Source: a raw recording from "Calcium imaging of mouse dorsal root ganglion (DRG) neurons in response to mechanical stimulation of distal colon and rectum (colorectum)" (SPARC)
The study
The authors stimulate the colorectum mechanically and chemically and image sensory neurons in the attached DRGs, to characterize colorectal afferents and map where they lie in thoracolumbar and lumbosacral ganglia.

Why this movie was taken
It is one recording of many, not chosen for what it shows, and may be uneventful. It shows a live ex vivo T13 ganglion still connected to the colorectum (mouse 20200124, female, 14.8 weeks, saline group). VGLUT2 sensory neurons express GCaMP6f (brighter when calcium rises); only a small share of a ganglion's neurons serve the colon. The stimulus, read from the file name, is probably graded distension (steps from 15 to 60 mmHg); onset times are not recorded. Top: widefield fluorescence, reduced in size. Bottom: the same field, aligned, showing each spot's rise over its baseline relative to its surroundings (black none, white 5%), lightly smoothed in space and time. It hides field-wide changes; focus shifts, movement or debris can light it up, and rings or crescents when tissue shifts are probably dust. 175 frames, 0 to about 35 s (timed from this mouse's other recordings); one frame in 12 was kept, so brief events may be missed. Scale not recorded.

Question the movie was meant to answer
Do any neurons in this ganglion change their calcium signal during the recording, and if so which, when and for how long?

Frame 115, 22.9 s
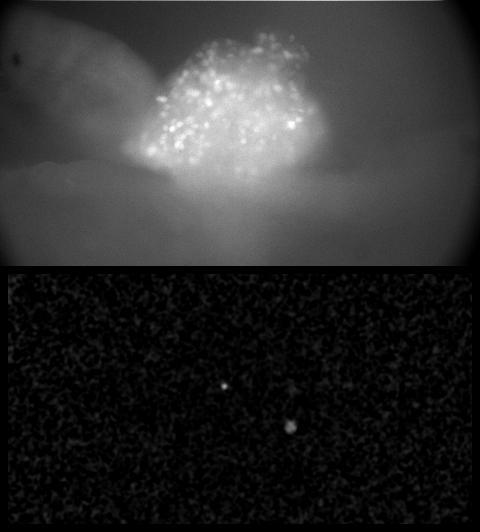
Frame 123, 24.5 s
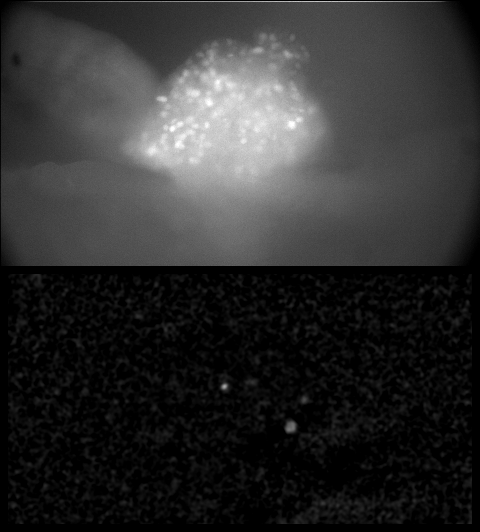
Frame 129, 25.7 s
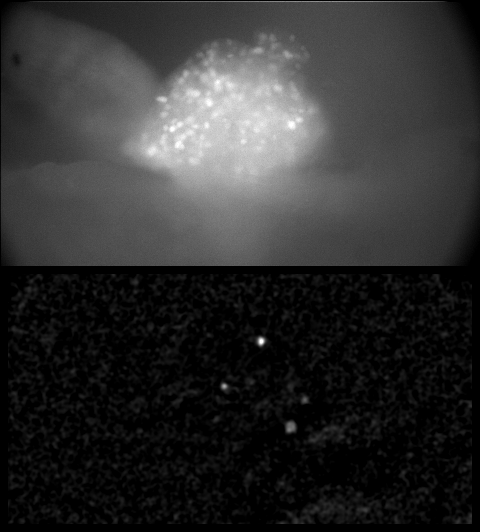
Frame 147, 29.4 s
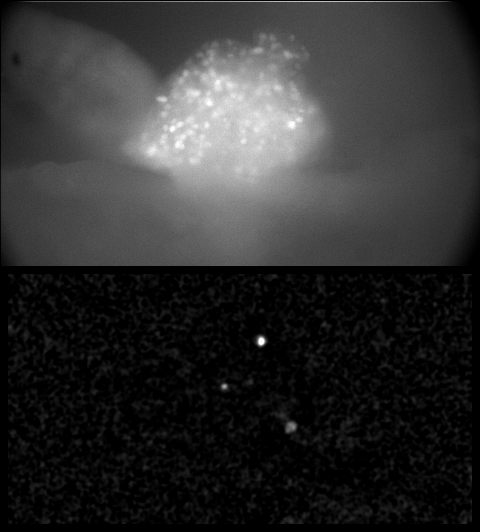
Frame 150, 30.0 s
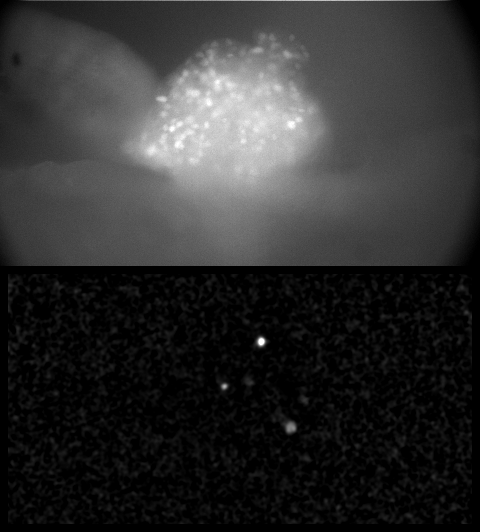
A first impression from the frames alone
A tissue shift just precedes the strongest neuron's onset and could be an internal marker of a mechanical event. Seen: diffuse streaks and a dark patch appear outside the ganglion at 24.5 s; the strongest neuron is near rest at 25.1 s, raised by 25.3 s and over 4% by 25.7 s. The diffuse signal fades around 29 to 30 s, while that neuron crests near 27 to 28 s and then declines slowly. Inference: the shift may be the pressure step or a contraction tugging on the nerve, which would give the missing stimulus time and make this neuron the best candidate for a mechanically driven afferent. The delay of somewhat under a second would suit a threshold crossed during a pressure rise, or slow conduction plus GCaMP rise time. Against this, there is one event only, and the central and lower-margin plateaus began before it. Direct tugging on the axon or ganglion, rather than colonic endings, could also excite the cell.

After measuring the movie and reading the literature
Tissue jolt marks inflation; neuron link not repeated
The ganglion's small jump at 24.5 s recurs in all three colon-inflation recordings and probably marks the strongest inflation step, but the bright neuron that lit up 0.8 s later did so at only one of three such jumps, so the link between the two is not shown and may be coincidence.

What cannot be tested comes first: there is no pressure record, no unstimulated recording and no known recording order, and a chance test leans weakly towards a link without establishing one.

A sensory neuron that turns on just after tissue moves is a natural candidate for a stretch-driven afferent, and both events are in the pixels. The tissue jumps at frame 123 and back at 148, about 5 s later. The neuron is at rest through frame 126 and clearly up at 127. It reaches 14% over its surroundings while the ring stays nearly constant, and the rise is present in the deposited pixels without my alignment. Keeping one frame in 12 could hide brief events and blurs the delay by 0.2 s, but cannot create a response lasting nearly 10 s. The bottom panel's temporal smoothing could advance an onset slightly; the timing used here comes from the top panel. The streaks outside the ganglion, by contrast, probably are a product of processing: the stack has been shifted to follow the ganglion, leaving blank padding and moving stationary background.

The jump itself repeats. All 3 of 3 distension movies contain this 5-s displacement and a smaller one 33 frames earlier; 0 of 3 shear movies have such position boundaries, although they do have isolated brightness changes. The protocol is four 5-s steps of 15 to 60 mmHg, and the source reports up to 50 um of movement at 60 mmHg. I infer that 24.5 s is the onset of the top step in this recording. The source already describes this movement; its Figure 3C caption suggests it is plotted.

The neuron does not repeat: 1 of 3 top steps. At the other two the change is -0.22% and +0.06%, where an injected 2% response would have been recovered as 1.5-1.8%. The spot was 11% active early in one of those movies, and 5.5% active in a shear movie with no jump. These are the first reader's refuting conditions. They show that the response is not reliable, not that the cell is indifferent to distension. Of its four distension-movie onsets, one follows a top step within 1 s (p 0.13) and two follow any step (p 0.056); for all listed cells, 4 of 46 follow a top step (p 0.063). I therefore prefer ongoing activity with a coincidental onset, at about 70%, over a variable or desensitising high-threshold afferent at about 22%. Ongoing DRG activity is known from another preparation. Direct tugging is not excluded, since true displacement could not be compared.

Seen: the repeated jump, and one response in three. Untested: cause, mechanism, and any ganglion or mouse beyond this one. What remains new beside PMC7991386 is only the use of motion as a clock for undated files.

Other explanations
(a) Genuine colorectal afferent, high-threshold, variable or desensitising, on top of ongoing activity. For: 0.6-0.8 s delay, plateau lasting the step, fall after release, no rise at the three weaker steps, p values of 0.056-0.13. Against: 1 of 3 top steps; active in 1 of 3 shear movies and before the top step in lyr0_2. Recent activity could have left it refractory in lyr0_2, not tested. About 22%.
(b) Direct tugging on axon or ganglion. Against: 2 of 3 jumps without response. True displacement could not be compared because the size of the correction in lyr1_2 and lyr0_2 is unresolved. About 5%.
(c) Movement, alignment or processing artefact as the neuron's signal. Against: begins 3-4 frames after the shift, compact, ring flat, present in deposited pixels with a fixed region. About 2%.
(d) Shift is a spontaneous contraction. Against: paired, about 5-s boundaries in 3 of 3 distension and 0 of 3 shear movies. About 5%.
(e) Different cells at the same pixel in other planes. Same place and similar shape in lyr0 and lyr1 close-ups; lyr2 is defocused, so its silence in lyr2_2 counts less, though a spot there reached 5.5% in lyr2_3.
Percentages for (a)-(c) and coincidence concern the neuron, those for (d) the shift.

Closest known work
Nearest: PMC7991386 (opened, passages): same preparation and stimulus-linked DRG movement, treated as a nuisance to correct. Left as new: only using that movement as a clock for files lacking onset times, and that this one cell responded at 1 of 3 top steps. PMC6513768 (opened, passages): 5-s 15-60 mmHg steps and LT/HT afferent classes by GCaMP6f, in lumbosacral rather than T13 DRG. PMC11017743 (opened, passages): spontaneous calcium transients in DRG neurons, GCaMP6s in vivo in inflamed mice, silenced by lidocaine; a different preparation. PMC3791392 (abstract only): stretch-activated firing of colonic afferent endings.

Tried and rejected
Corrections to my first draft: I wrote that the neuron's lyr0_2 onsets (18, 43, 61) match no step; frame 61 lies 4 frames after the extrapolated step at 57, although the net change there was -1.1%. I also wrote that comparable or larger jumps left it silent; correction size is unresolved, so size cannot be compared.
Measurements against or complicating my reading: shear movies are not free of field changes: lower-right or whole-field spikes at frame 31 (z 9.9, -0.4% field brightness) in lyr1_3, 26 (z 9.3) in lyr0_3 and 45-46 (z 6.3) in lyr2_3, without paired dy boundaries. Extra dy boundaries occur at 126, 133, 141 (main) and 124, 136 (lyr0_2), mostly during correction. lyr0_2 brightness dips near frames 55-62. The population change at the step was 5 of 60 spots here (95th percentile 5) and 1 of 41 and 2 of 41 elsewhere; many spots are rim noise. In lyr2_2 the cell at x279,y162 has onsets 87 and 120, 5 frames after two steps, but also 74, 97, 140.
Rejected: absolute displacement, since padding and residual jumps of about 0.45 px disagree; the first-row ramp as a stimulus trace, since it is identical in shear. A check failed on a library argument.

